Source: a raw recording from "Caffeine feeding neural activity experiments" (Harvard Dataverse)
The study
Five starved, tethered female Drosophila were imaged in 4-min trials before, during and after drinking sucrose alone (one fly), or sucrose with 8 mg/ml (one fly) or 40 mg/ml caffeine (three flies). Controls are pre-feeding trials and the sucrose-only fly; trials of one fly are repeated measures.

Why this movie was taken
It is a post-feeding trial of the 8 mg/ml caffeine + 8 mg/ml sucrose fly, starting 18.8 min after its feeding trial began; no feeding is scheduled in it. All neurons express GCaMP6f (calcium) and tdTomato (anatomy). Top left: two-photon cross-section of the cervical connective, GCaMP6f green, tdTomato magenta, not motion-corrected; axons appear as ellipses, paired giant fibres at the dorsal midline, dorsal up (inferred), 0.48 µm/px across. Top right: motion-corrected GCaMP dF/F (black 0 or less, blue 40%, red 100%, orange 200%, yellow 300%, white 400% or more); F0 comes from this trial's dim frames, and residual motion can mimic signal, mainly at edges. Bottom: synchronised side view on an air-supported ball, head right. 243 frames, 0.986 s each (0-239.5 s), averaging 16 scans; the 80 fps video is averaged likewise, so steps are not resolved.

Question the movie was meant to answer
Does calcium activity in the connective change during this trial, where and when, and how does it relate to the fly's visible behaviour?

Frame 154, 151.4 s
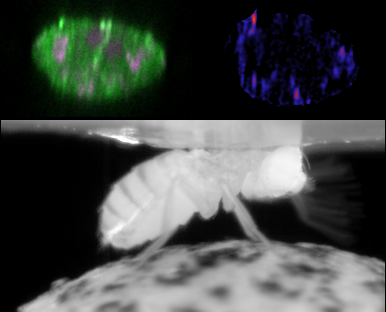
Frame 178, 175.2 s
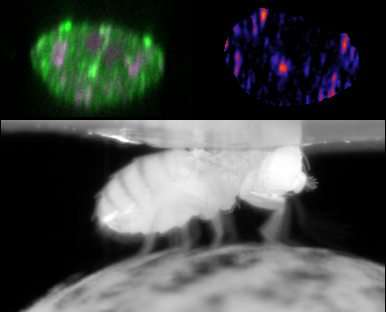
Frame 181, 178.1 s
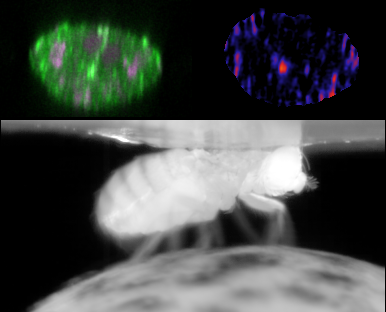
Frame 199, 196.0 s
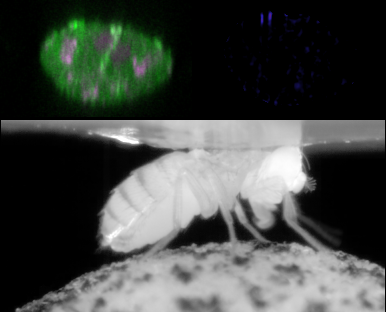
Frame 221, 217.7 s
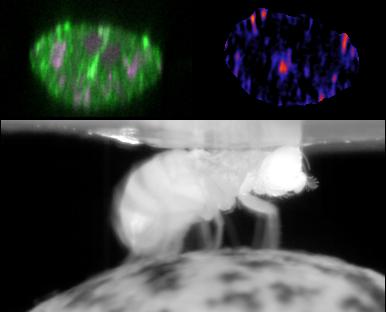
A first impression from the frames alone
A dorsolateral bundle fires on both sides in a motionless fly about four seconds before driving. Seen: after more than ten seconds of stillness the bundle starts rising at 170.2 s and reaches about 180% (counterpart about 100%) by 172.2 s, with raw GCaMP also brighter. Legs begin to move at 172-173 s and clear driving starts at 174.2 s. Earlier stationary rises at 111.8 and 138.6 s also came before bouts. Repeated probable proboscis extensions in the preceding 12 s had little effect on it. Inference: preparation, arousal, or head or neck control. Against a pure preparatory role, many bouts lack this prelude and the 182-189 s response led to no bout for about ten seconds.

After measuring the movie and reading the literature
Paired nerve signal in a still fly, not predictive
In one fly, a pair of nerve-fibre bundles in the neck lit up about two seconds before a visible leg moved and four before it drove the ball, but over 23 movement onsets in this trial and 15 in a later one the bundles were not reliably more active before movement than chance predicts.

The claim that this bundle heralds movement failed its main test: above-chance activity before onset was found in 0 of 2 trials of this fly. Tests of cause (80 fps tracking of proboscis and ball height, remaining trials) could not be run.

The event itself is real. With visible legs, head and ball still for about ten frames, a left dorsolateral axon bundle and its right counterpart brighten from frame 173, reaching 105% and 59% dF/F as region means. Raw GCaMP more than doubles. tdTomato rises there too, by 14-40%, so some local motion or bleed-through contributes; but green/red nearly doubles on both sides and the interior is flat. A leg first moves at frame 175 and the ball is driven from 177.

Averaging 16 scans per frame blurs timing by up to a second, and F0 from dim frames scales the percentages, but neither could create the raw rise. Axial motion cannot be measured in a single plane, and far-side legs may be missed. The excerpt did matter: selecting one event made a sporadic signal look predictive. The fly was also not wholly motionless, since its proboscis pumped and then changed pose, and the earlier 'stationary' examples occurred during foreleg movement.

Across 23 onsets, pre-onset left activity was 10.4% against 11.4% by chance (p 0.67; right p 0.97). Defining bouts by a walk-related central axon gave p 0.28 (raw left 0.108). The later trial gave 10.7 against 7.7% (15 onsets, p 0.16), slightly favouring a prelude. The test would catch a prelude before half the bouts, but often miss one before a quarter, and its positive control was weaker in the later trial (p 0.07). A rare prelude survives: 3 of 7 crossings here began with the ball still and preceded an onset within 4 s. But 3 of 7 began during ball blur, and 1 of 7 was followed by long standing.

What the bundle carries is untested. Bright frames tend to coincide with silence of the walk axon (p 0.056 and 0.03, post hoc, 20 and 8 frames), but the right region was brighter during walking, so the pause reading is weak. Sustained proboscis extension alone is insufficient.

The nearest known result is the dorsal moonwalker ascending axons, with left-right-matched transients linked to limb push-down; ascending neurons for rest and proboscis extension are known too, as is sub-second pre-walk activity in the brain. The source passages report walking fluctuations and late high-caffeine waves, not this. Other flies' lateral axons could not be matched; one gave p 0.04 and 0.08, uncorrected. What remains is one bundle's sporadic events in one fly.

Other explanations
Probabilities overlap, because the content of the signal is a separate question from its timing.
1) Preparation or arousal before a bout (about 15%, as an occasional prelude): for, this event; 3 of 7 main crossings began still with an onset within 4 s; 2 of 2 still-start crossings in the other trial had one 4.9 s later; other-trial mean above null. Against, 0 of 2 trials above chance, 3 of 7 and 4 of 6 crossings during ball blur, and 19 of 23 main onsets without a mean above 20%.
2) Proboscis state (about 30%): for, the proboscis changes pose in frames 173-176 and is out at frames 9-12 and 115-118 and, in the other trial, 232-235. Against, it is out with the bundle dim at frames 13-15 and 48-50 of the other trial, and pumps in 166-172 with the bundle silent. Proboscis tracking was not quantified across events.
3) Leg push-down or muscle tension without stepping, dMAN-like (about 20%): not tested.
4) Tissue motion, focus or edge artefact as the whole cause (about 5%): for, edge location and tdTomato +14 to +40%; against, green/red, bilaterality, flat interior. Axial movement cannot be measured in one plane.
5) Caffeine effect: untestable, one low-dose fly with no pre-feeding trial available.

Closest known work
Nearest: PMC6197219 (Chen 2018; passages opened). Dorsal moonwalker ascending axons in the same connective view give conspicuous left-right-correlated transients (r 0.96), linked to limb push-down. Same: bilateral dorsal transients. Differs: identified cells; here an unidentified bundle in a pan-neuronal line, left-right r 0.78 and 0.59, push-down not measured. What would be left as new is only the description of this bundle's sporadic events in one fly.
PMC10076225 (Chen 2023; passages opened): ascending neurons encode walking, rest, grooming, proboscis extension. Differs: identified lines, quantified behaviour.
PMC9605690 (Aymanns 2022; passages opened): dorsal DNs encode walking, few encode rest; population states diverge in rest just before walking. Differs: descending only; no seconds-long dorsolateral prelude in the passages read.
PMC10168698 (Aimon 2023; passages opened): some brain regions rise hundreds of ms before spontaneous walking. Differs: brain, shorter lead.
PMC9411199 (source; passages opened).

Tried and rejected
Generic walk signal: not supported for the left bundle, lower when the ball moves (9.5 vs 13.5%); the right ROI goes the other way (19.5 vs 13.7%), so the two sides are not equivalent over the trial. Foreleg signal: correlation with foreleg image intensity -0.10 to 0.14. Sustained proboscis extension as sufficient: rejected by frames with it out and the bundle dim. Duplicate frames and in-plane displacement as whole cause: rejected. Other flies: no homology established. Limits: the blur threshold agrees with the central axon in 86% of main frames; in the other trial the ball is blurred about 80% of the time, so onsets are few. The right ROI also picks up broader lateral activity during walking.

